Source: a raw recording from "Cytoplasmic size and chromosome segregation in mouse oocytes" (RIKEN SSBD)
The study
The authors artificially halve or double the cytoplasm of mouse oocytes, film controls alongside, and ask whether cytoplasmic size affects the spindle and chromosome segregation in meiosis I.

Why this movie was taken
It is one of many recordings made to compare oocytes of different cytoplasmic size. Whether this one is halved, doubled or control was not recorded; the meaning of "L41" is not given. Nobody chose it for what it shows, so it may be uneventful. Left: confocal fluorescence, a maximum projection of 11 planes 4 µm apart, so depth is lost. Green (EGFP) is probably spindle microtubules and magenta (mCherry) probably chromosomes; both are inferred. Right: transmitted light, middle plane only. Scale 0.119 µm per pixel, field 53 µm, so only part of the oocyte may be in view. 199 frames, about 5.03 min apart, 0 to 995 min; the stage at the first frame is not recorded. 18 frames are missing and black. Jumps of the whole field are probably the microscope re-centring. Images are smoothed (gamma 0.8), with one fixed contrast per channel, so a weak channel can show mostly background; bleaching is uncorrected.

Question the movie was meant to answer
How do the spindle and chromosomes behave over time in an oocyte of a given cytoplasmic size?

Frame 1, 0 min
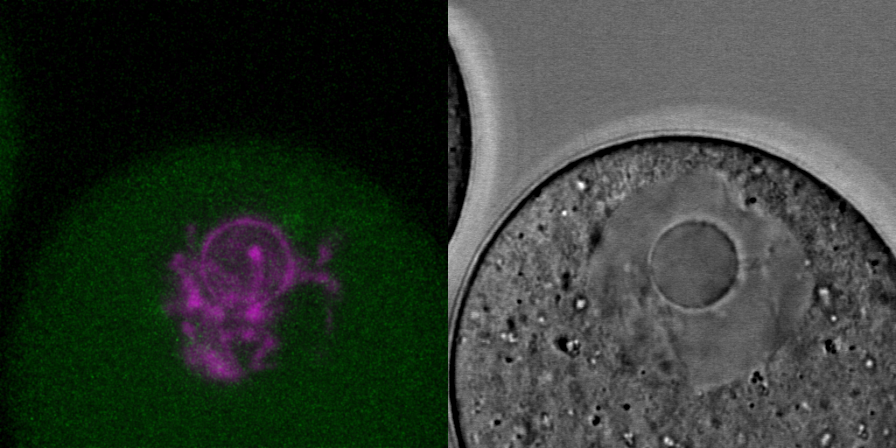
This is a mouse oocyte still in prophase I. Its germinal vesicle, the large nucleus, holds 20 bivalents, each a pair of homologous chromosomes joined by crossovers. In other work, Cdk1 activation breaks down the nuclear envelope, the chromosomes condense, and acentriolar microtubule-organising centres build a bipolar spindle without centrioles. The spindle aligns the bivalents and moves to the cortex, where homologues separate and half are discarded in a small polar body. The experiment asks whether cytoplasmic volume, which sets the supply of spindle components and the dilution of nuclear factors, alters this sequence.

Here the germinal vesicle still excludes cytoplasmic granules and keeps a sharply bounded nucleolus about 10 µm wide. Chromatin, the probable mCherry signal, rims that nucleolus and extends in clumps through the nucleus, the surrounded-nucleolus arrangement typical of fully grown, competent oocytes. The envelope's angular outline may mean breakdown is near, but manipulation could also have deformed it. EGFP is diffuse through the cytoplasm, with at most a faint patch beside the nucleus, so no spindle has formed. The visible curvature suggests a diameter of about 54 µm, below the usual 70–80 µm (PMC4728387). Halving the volume of such a cell would give roughly 56–64 µm, so this would fit a halved oocyte, but only tentatively.

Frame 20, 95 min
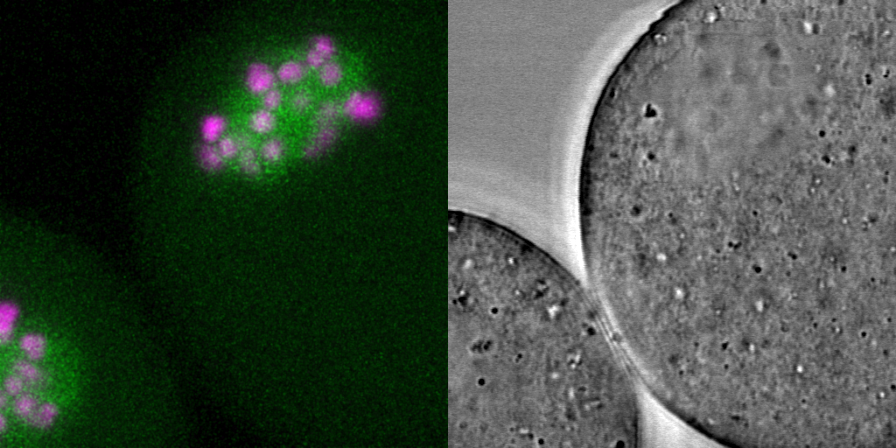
The oocytes have broken down their nuclei and are assembling microtubules around condensed bivalents, but the cell now in view is not the one first shown. Within a single 5-minute interval the first oocyte loses its nuclear boundary and nucleolus, and by 15 min its chromatin has gathered into a compact clump, as expected when Cdk1 activates. EGFP appears faintly beside the chromosomes at 30 min and surrounds them by 50 min, fitting microtubule nucleation near chromatin, probably aided by Ran-GTP and microtubule-organising centres.

The field then shifts to a neighbour whose nuclear breakdown was not seen; its chromosomes are already condensed when they enter view at 50 min. Its microtubule mass is nearly round at 60–65 min, about 20 by 17 µm, and becomes an oval of about 22 by 14 µm by 75–95 min, while clustered chromosomes separate into discrete bodies across it, with several at its edge. Microtubule pushing probably spreads them. In other mouse oocytes this precedes a prometaphase belt; no clear poles or aligned plate are visible here. Both cells' outlines suggest diameters of roughly 50–55 µm, again only tentatively fitting halved oocytes.

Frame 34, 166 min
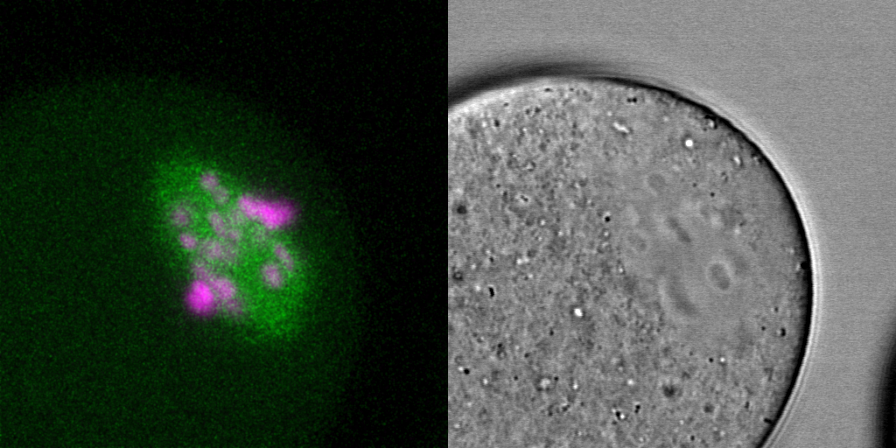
The oocyte is turning its oval microtubule mass into a bipolar spindle and drawing its bivalents toward the middle, the step the earlier note was waiting for. At 106–121 min the mass is about 23 by 14 µm and the bivalents lie throughout it and along its edges. By 131–141 min it has lengthened further, and by 156 min it tapers at both ends, with microtubules extending beyond most chromosomes. Its apparent length peaks near 28 µm at 151–156 min while its width hardly changes. In other work, kinesin-5 pushes antiparallel microtubules apart while organising centres sort to the poles, and probably the same happens here.

Bright bivalent groups now flank the spindle's waist, with others between them, suggesting a prometaphase belt around its surface. Alignment is incomplete: at 166 min some bivalents remain nearer the poles, so this is not metaphase.

The spindle lies off-centre in granule-poor cytoplasm, but the cell shifts too, so its changing orientation could reflect rolling of the oocyte. Separation of homologues has not begun.

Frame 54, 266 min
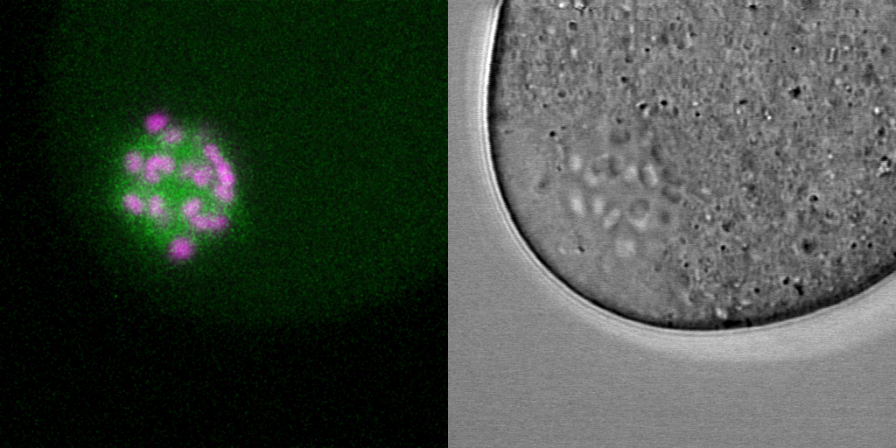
The oocyte is holding its bivalents together on the spindle while the spindle probably tilts toward an end-on view. At 181 min the spindle lies sideways, about 23 µm long, with bivalents gathered more closely around its waist and microtubules clear of chromosomes toward both poles. From 201 to 231 min it appears to shorten, and by 251–266 min bivalents lie across a disc about 15 µm wide, close to the width of the earlier belt. That match favours a belt or plate seen from near a pole over loss of bipolarity, but a collapsed projection cannot exclude real shortening or rounding.

The spindle and its granule-poor zone shift together around the oocyte's periphery, probably because the cell rolls; no clear approach to the cortex accompanies this.

The chromosome bodies form one group, so homologues have not visibly separated. In other mouse oocytes, this stage lasts hours while kinetochores stabilise attachments and correct errors, under spindle-checkpoint restraint of APC/C. Alignment cannot be judged well from this angle.

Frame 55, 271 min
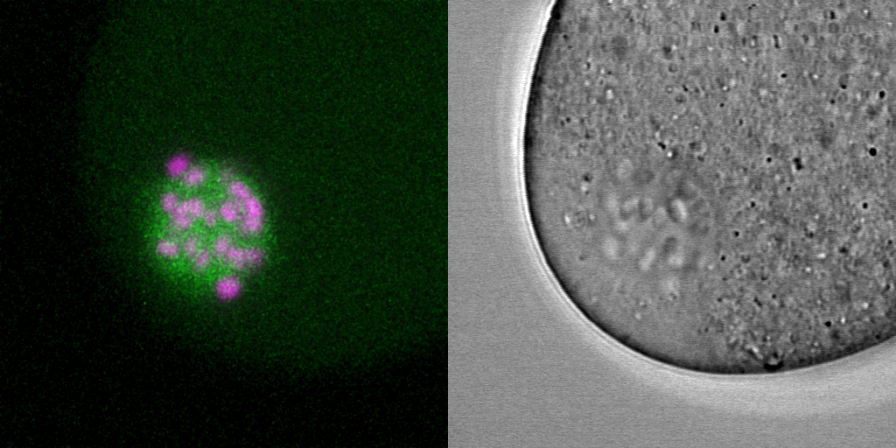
The oocyte is still holding its bivalents together as one set, with no visible sign of homologue separation in these five minutes. The cell edge, the granule-poor zone and the spindle all shift together, so most of the displacement is drift or re-centring, not spindle migration; the gap to the cortex does not clearly close.

Within that shift, the chromosome group turns by roughly 10° while keeping its arrangement and its width of about 15 µm. The same outlying bivalents mark its opposite edges and the same curved row lies along one flank, so this is mainly rotation of the whole assembly, by cell rolling or spindle turning. Small changes in spacing could be bivalent movement or a changed tilt.

Many bivalents are visible across the disc in the single transmitted-light plane, which modestly supports a belt or plate seen near end-on. The microtubules extend further on the cortical side, probably because the spindle is slightly tilted.

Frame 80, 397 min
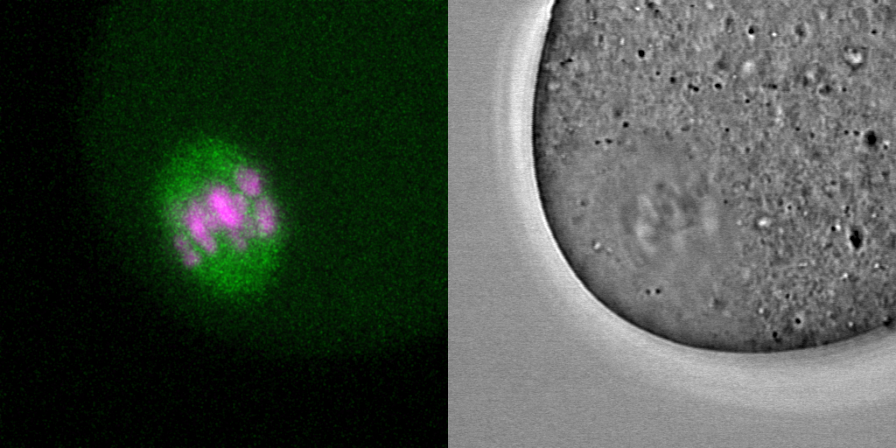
The oocyte has kept a bipolar spindle and now holds its bivalents in a metaphase-like equatorial band, still without separating homologues. Through 312 min roughly 20 bodies fill a disc, its centre as well as its rim, so the earlier surface belt has probably become a plate. From 332 min the assembly turns toward side-on: the bivalents form a band with microtubules on both sides, and by 397 min the spindle is a broad barrel about 20 µm long. This confirms that bipolarity was never lost, so most of the intervening roundness was viewing angle. The spindle does not, however, regain the 24–28 µm it spanned at 151–181 min, so it has probably also compacted while its bivalents aligned; residual tilt could account for part of the difference.

Several bivalents now look elongated along the spindle axis, probably because bi-oriented homologous kinetochores are pulled toward opposite poles while arm cohesion holds the crossovers. The band is about 7 µm thick and uneven, so some alignment may be incomplete, although residual tilt would also broaden it.

The chromosome-to-cortex distance stays near 14 µm, so migration is not evident. Cell rolling or spindle rotation could explain the turn.

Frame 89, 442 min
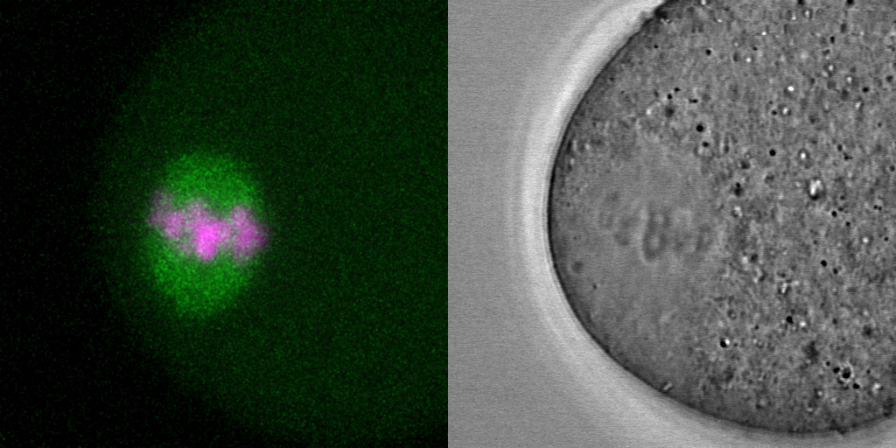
The oocyte is maintaining a metaphase I spindle and its bivalents now sit more squarely across the equator, although homologues have not separated. The oblique, ragged set at 397 min lies by 432 min as a band nearly perpendicular to a spindle still about 20 µm long. The band turns further than the spindle outline does, so bivalents may have moved into line, but a changing viewing tilt would also straighten it. By 442 min it is slightly stepped again, so alignment still fluctuates.

In transmitted light, several bivalents form parallel bars or loops stretched pole to pole. This strengthens the case for bi-orientation: kinetochores probably pull homologues apart while arm cohesion beyond the crossovers holds them together. Nothing here reports checkpoint or APC/C activity.

The spindle lies roughly parallel to the nearest cortex. The chromosome-to-cortex gap is about 13 µm, a decrease too small to establish migration. In other mouse oocytes, the spindle usually travels pole first, and neither pole leads toward the nearby cortex here.

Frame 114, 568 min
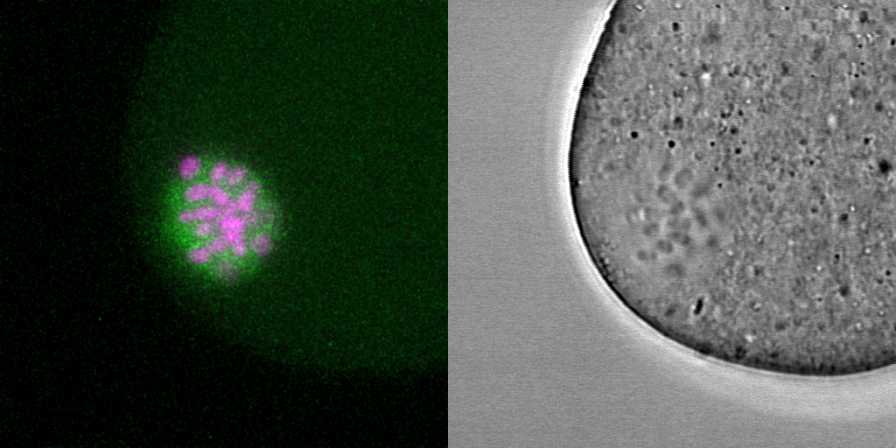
The oocyte is still holding its 20 or so bivalents together in metaphase I while its spindle turns from side-on to nearly end-on. At 462 min the bivalents are thick bars stretched pole to pole. By 482 min the whole band has swung obliquely, and between 503 and 548 min it opens into a disc. At 568 min many bars have become round spots, as expected when axially stretched bivalents are viewed down the spindle, which further supports bi-orientation.

The microtubules now occupy a rounded area about 14–15 µm across, probably the spindle's width rather than a shortened spindle. Roughly 20 bodies remain countable, whereas separated homologues would probably give overlapping sets, so anaphase is unlikely, though this view could hide an early split. One body stays at the disc's edge, a possible poorly aligned bivalent.

The gap from chromosomes to cortex narrows from about 13 to 11 µm between 508 and 568 min. This is at most a slight approach, which a change of tilt or cell rolling could also produce, not the long pole-first migration known from other mouse oocytes. More than eight hours after nuclear breakdown, prolonged metaphase remains within the range known for mouse oocytes.

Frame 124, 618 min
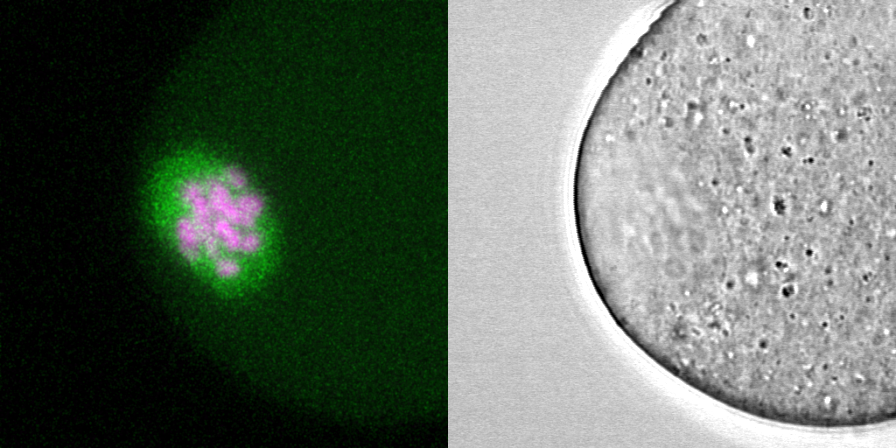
The oocyte is still in metaphase I, with its bivalents held as one set while the spindle rocks in and out of an end-on view. The spindle tilts partly by 583–593 min. At 603–608 min it again points nearly along the line of sight, and about 20 compact bodies spread across its disc, which argues against homologue separation up to then.

By 618 min the spindle lies obliquely, with microtubules clear of the chromosomes toward both ends over about 20 µm. Several bivalents look stretched along that axis in transmitted light, again fitting bi-orientation with arm cohesion intact. The recovered length supports viewing angle over shortening; the stronger EGFP is probably polar microtubules coming into view, although real microtubule gain is possible.

The cortex-facing end now appears within 2–3 µm of the cell edge, but the chromosomes remain about 11 µm away. That favours pivoting of the spindle, or rolling of the cell, over migration. The edge body reappears at 603–608 min, so it may simply be a rim bivalent.

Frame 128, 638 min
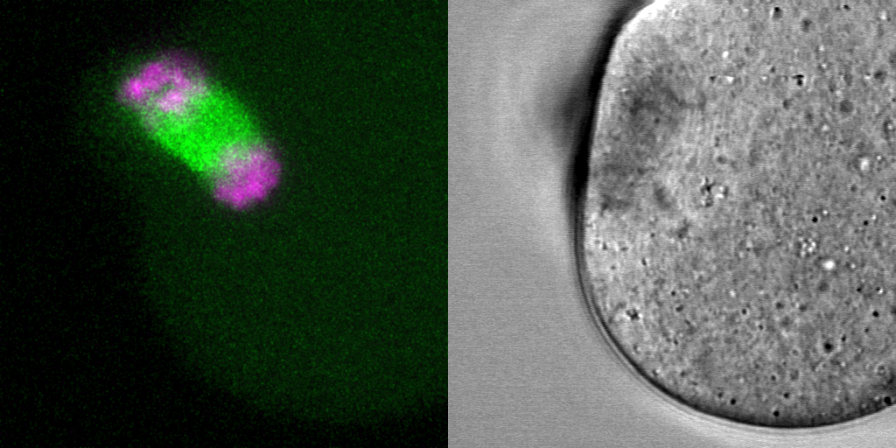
The oocyte has entered anaphase I: its homologues part, and the whole spindle swings pole-first toward the cortex as they do. By 628 min the single set has become two bands about 6 µm apart; they reach roughly 16 µm at 633 min, then hold near 14–15 µm. Such an abrupt, nearly synchronous split fits APC/C activation and separase cleaving arm cohesin, though neither is reported here. Two small bodies trail the outer set at 633 min; by 638 min no isolated chromosome is visible between the sets.

Within ten minutes the line joining the sets turns, in projection, from about 65° to 15° away from perpendicular to the cortex, and the spindle's midpoint rises from about 10 to 5 µm below it. In other mouse oocytes, Cdk1 inactivation triggers formin-built F-actin that pushes the anaphase spindle into the cortex, even when earlier migration failed (PMC6168559). Actin is unlabelled here, but the same push is probable.

The cortex bulges in two lobes at 633 min and the outer set reaches the cell edge, so polar body extrusion has probably begun. At 638 min microtubules form a narrower, brighter bundle between the compacted sets, probably antiparallel microtubules joining a central spindle, although tilt could add brightness. Cytokinesis is not yet visibly complete.

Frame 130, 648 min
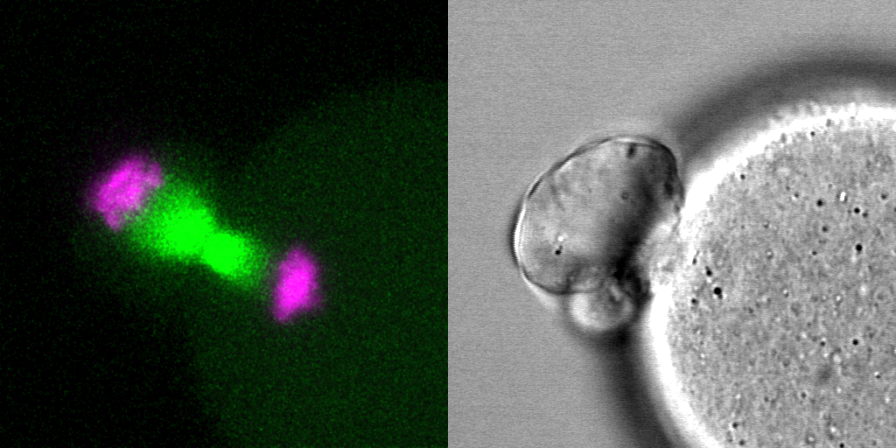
The oocyte is pinching off its first polar body, with one homologue set carried into it and the other kept just inside the egg. In ten minutes the sets move from about 14 to 23 µm apart, and nearly all of this is outward: the inner set stays 11–12 µm below the egg's surface while the outer set ends about 10 µm beyond it. The spindle's midpoint has reached the cell edge and its axis stands nearly perpendicular to it. Central-spindle sliding probably lengthens the spindle while a push from the cytoplasm, actin-driven in other mouse oocytes (PMC6168559), carries its outer half out of the egg.

The microtubules now form two bright lobes joined at a narrow waist, which lies at the neck between polar body and oocyte. The actomyosin ring is probably squeezing the central spindle there into a midbody. The bridge persists, so abscission is not complete.

The polar body is roughly 20 by 15 µm beside an oocyte about 50–55 µm wide, and a small bleb-like lobe adjoins it. The oocyte's cortex has rounded up again. No chromosome is visible in the bridge, so any lagging at 633 min seems resolved, but equal chromosome numbers cannot be confirmed in such compact sets.

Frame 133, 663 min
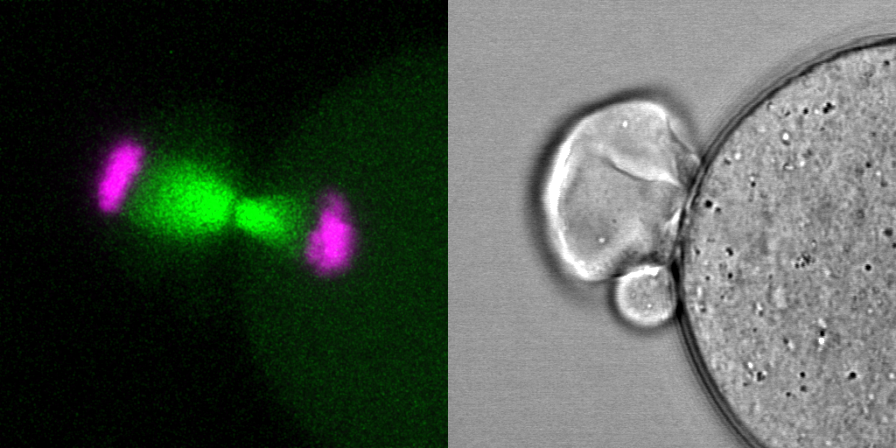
The oocyte is finishing polar body formation: the neck between the two cells has tightened and the central spindle is maturing into a midbody. The chromosome sets separate from about 23 to 26 µm, nearly all of it by 653 min, so anaphase elongation has probably almost stopped, although tilt could contribute. The narrow microtubule waist becomes a thin gap in EGFP by 653 min and a clearer one at 663 min. In other cells, dense midbody proteins can mask or exclude labels where antiparallel microtubules overlap, so this gap does not prove abscission.

Microtubules fan out more broadly on the polar-body side and grow dimmer, probably because they are disassembling as well as spreading. The polar body's chromosomes form a thin bar and the oocyte's an irregular plate, with no decondensation or stray chromosome visible. The adjoining small lobe has rounded into a sphere about 7 µm wide without detectable chromatin, so it is probably a cytoplasmic bleb or fragment.

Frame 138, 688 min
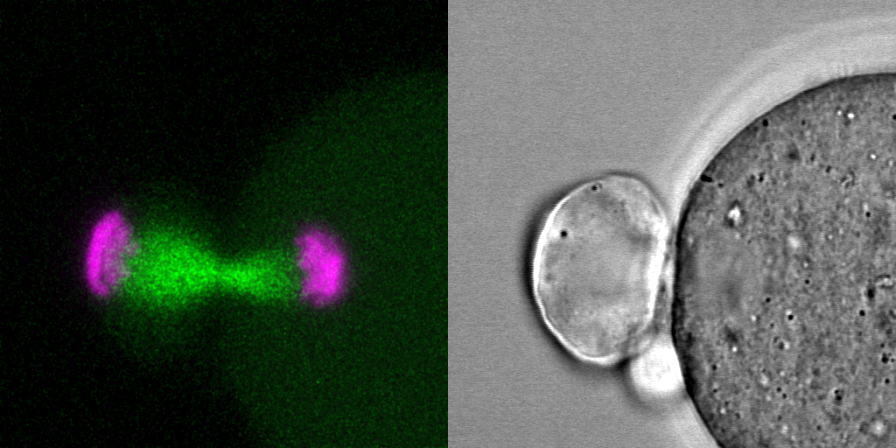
The oocyte and its polar body stay joined by a midbody bridge while the central spindle slowly loses microtubules. The chromosome sets remain about 26 µm apart, supporting the earlier reading that anaphase elongation has ended. The line joining them turns by about 13°, probably because the cell pair rolls.

EGFP dims in both lobes, most clearly on the egg side, which fits microtubule disassembly, with bleaching a possible contributor. The gap at the neck fades at 678 min, narrows again at 683 min and is bridged by signal at 688 min. This further weakens abscission as its cause; tilt could alternately reveal and hide a masked overlap zone.

The polar body loses its creases and becomes a smooth oval, probably as its cortex relaxes after furrowing, though focus also changes. Its chromosomes now form a thicker arc with fainter material facing the bridge, perhaps a plate tilting or chromosome arms spreading. Both sets still look condensed and no nucleus appears, consistent with meiosis I passing to meiosis II without interphase.

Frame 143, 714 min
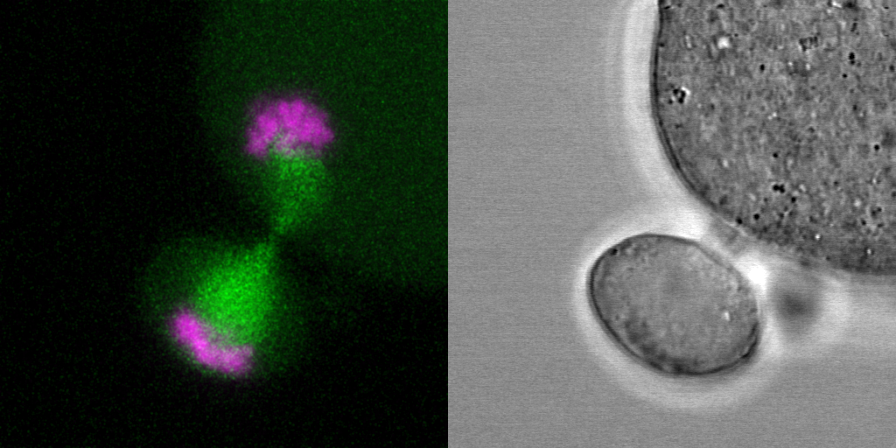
The oocyte and its polar body are still tethered by the midbody bridge, and the spindle remnant now bends there like a hinge. The pair rolls by about 50°, but the line joining the chromosome sets turns by about 70°. The angle between the spindle halves grows from roughly 15° to 25°, so the polar body is probably pivoting on its neck, though tilt contributes. The sets stay 26–27 µm apart, confirming that elongation has stopped.

Microtubules still cross the neck at 699 min. By 709–714 min their link is thin and faint and the egg-side half is dimmer, fitting central-spindle disassembly. The gap at 693 min closes by 699 min, so it was not abscission; whether the membranes have since separated cannot be seen.

The oocyte's chromosomes widen from a compact bar into a dimmer, lumpy disc by 709 min. Rotation toward a face-on view probably explains much of this; loosening before metaphase II assembly is possible. No nucleus forms and no metaphase II spindle is visible yet.

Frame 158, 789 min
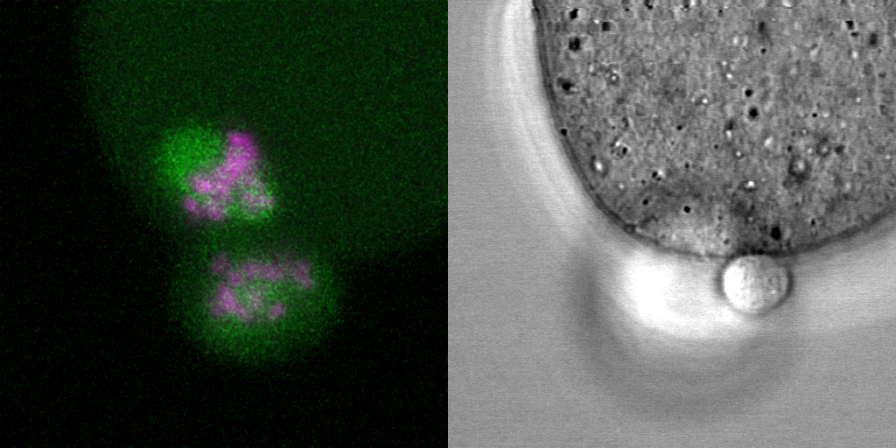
The oocyte is entering meiosis II without an interphase, building a new spindle around its retained chromosomes. By 724 min its chromosome disc has loosened into discrete bodies, supporting the earlier suggestion of loosening, and by 739–749 min these surround a rounded microtubule mass about 12 µm wide. The mass then elongates to about 18–19 µm by 764–774 min; persisting or reactivated Cdk1 probably drives this. In other mouse oocytes the second spindle also forms in under an hour, against hours for the first, helped by factors that rise in the cytoplasm by then (PMC7253481). At 789 min the chromosomes form a broad, irregular group, with a strong microtubule lobe on one side and weaker signal on the other. A tilted bipolar spindle or uneven poles could explain this, so metaphase II is not established.

The microtubule link through the neck is undetectable by 724 min, and the two chromosome sets draw together from about 27 to 18 µm by 734 min, mainly because the polar body's set moves in from its far side. The central spindle probably no longer holds them apart. Membrane abscission remains unproven.

The polar body's chromosomes stay a compact plate or ring until about 754 min, then break into scattered bodies by 764–769 min, later than the egg's. Its EGFP becomes diffuse, with no clear spindle. Its later dimming partly reflects rolling out of the imaged planes. Neither cell forms a nucleus.

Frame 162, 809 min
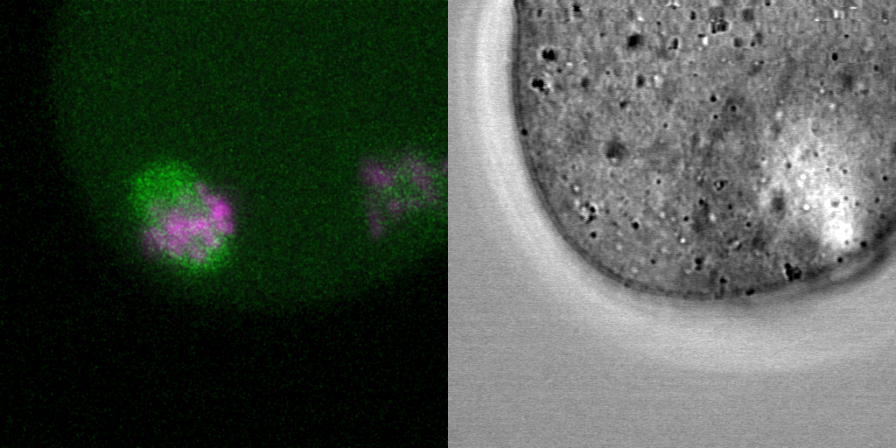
The oocyte is gathering its retained chromosomes across a meiosis II spindle. The broad, irregular group at 789 min becomes a more compact, lumpy band about 6 µm thick by 809 min, roughly perpendicular to a spindle about 16 µm long. Microtubules now show on both sides of it, favouring a bipolar spindle. The lobe facing away from the nearby cortex's lower curve stays stronger, so the chromosomes are off-centre or the spindle is tilted. Kinetochore attachments are probably drawing sister pairs toward the equator, but metaphase II is not certain.

The spindle runs roughly along the cortex, as in other mouse oocytes, and keeps its place relative to the cell edge. The polar body's set, however, moves away steadily, from about 14 to 26 µm in projection, until it overlaps the oocyte. Either the polar body slides over the surface or the oocyte rolls about an axis near the spindle; neither proves abscission. Its chromosomes remain scattered, without a clear spindle, and dim partly through depth.

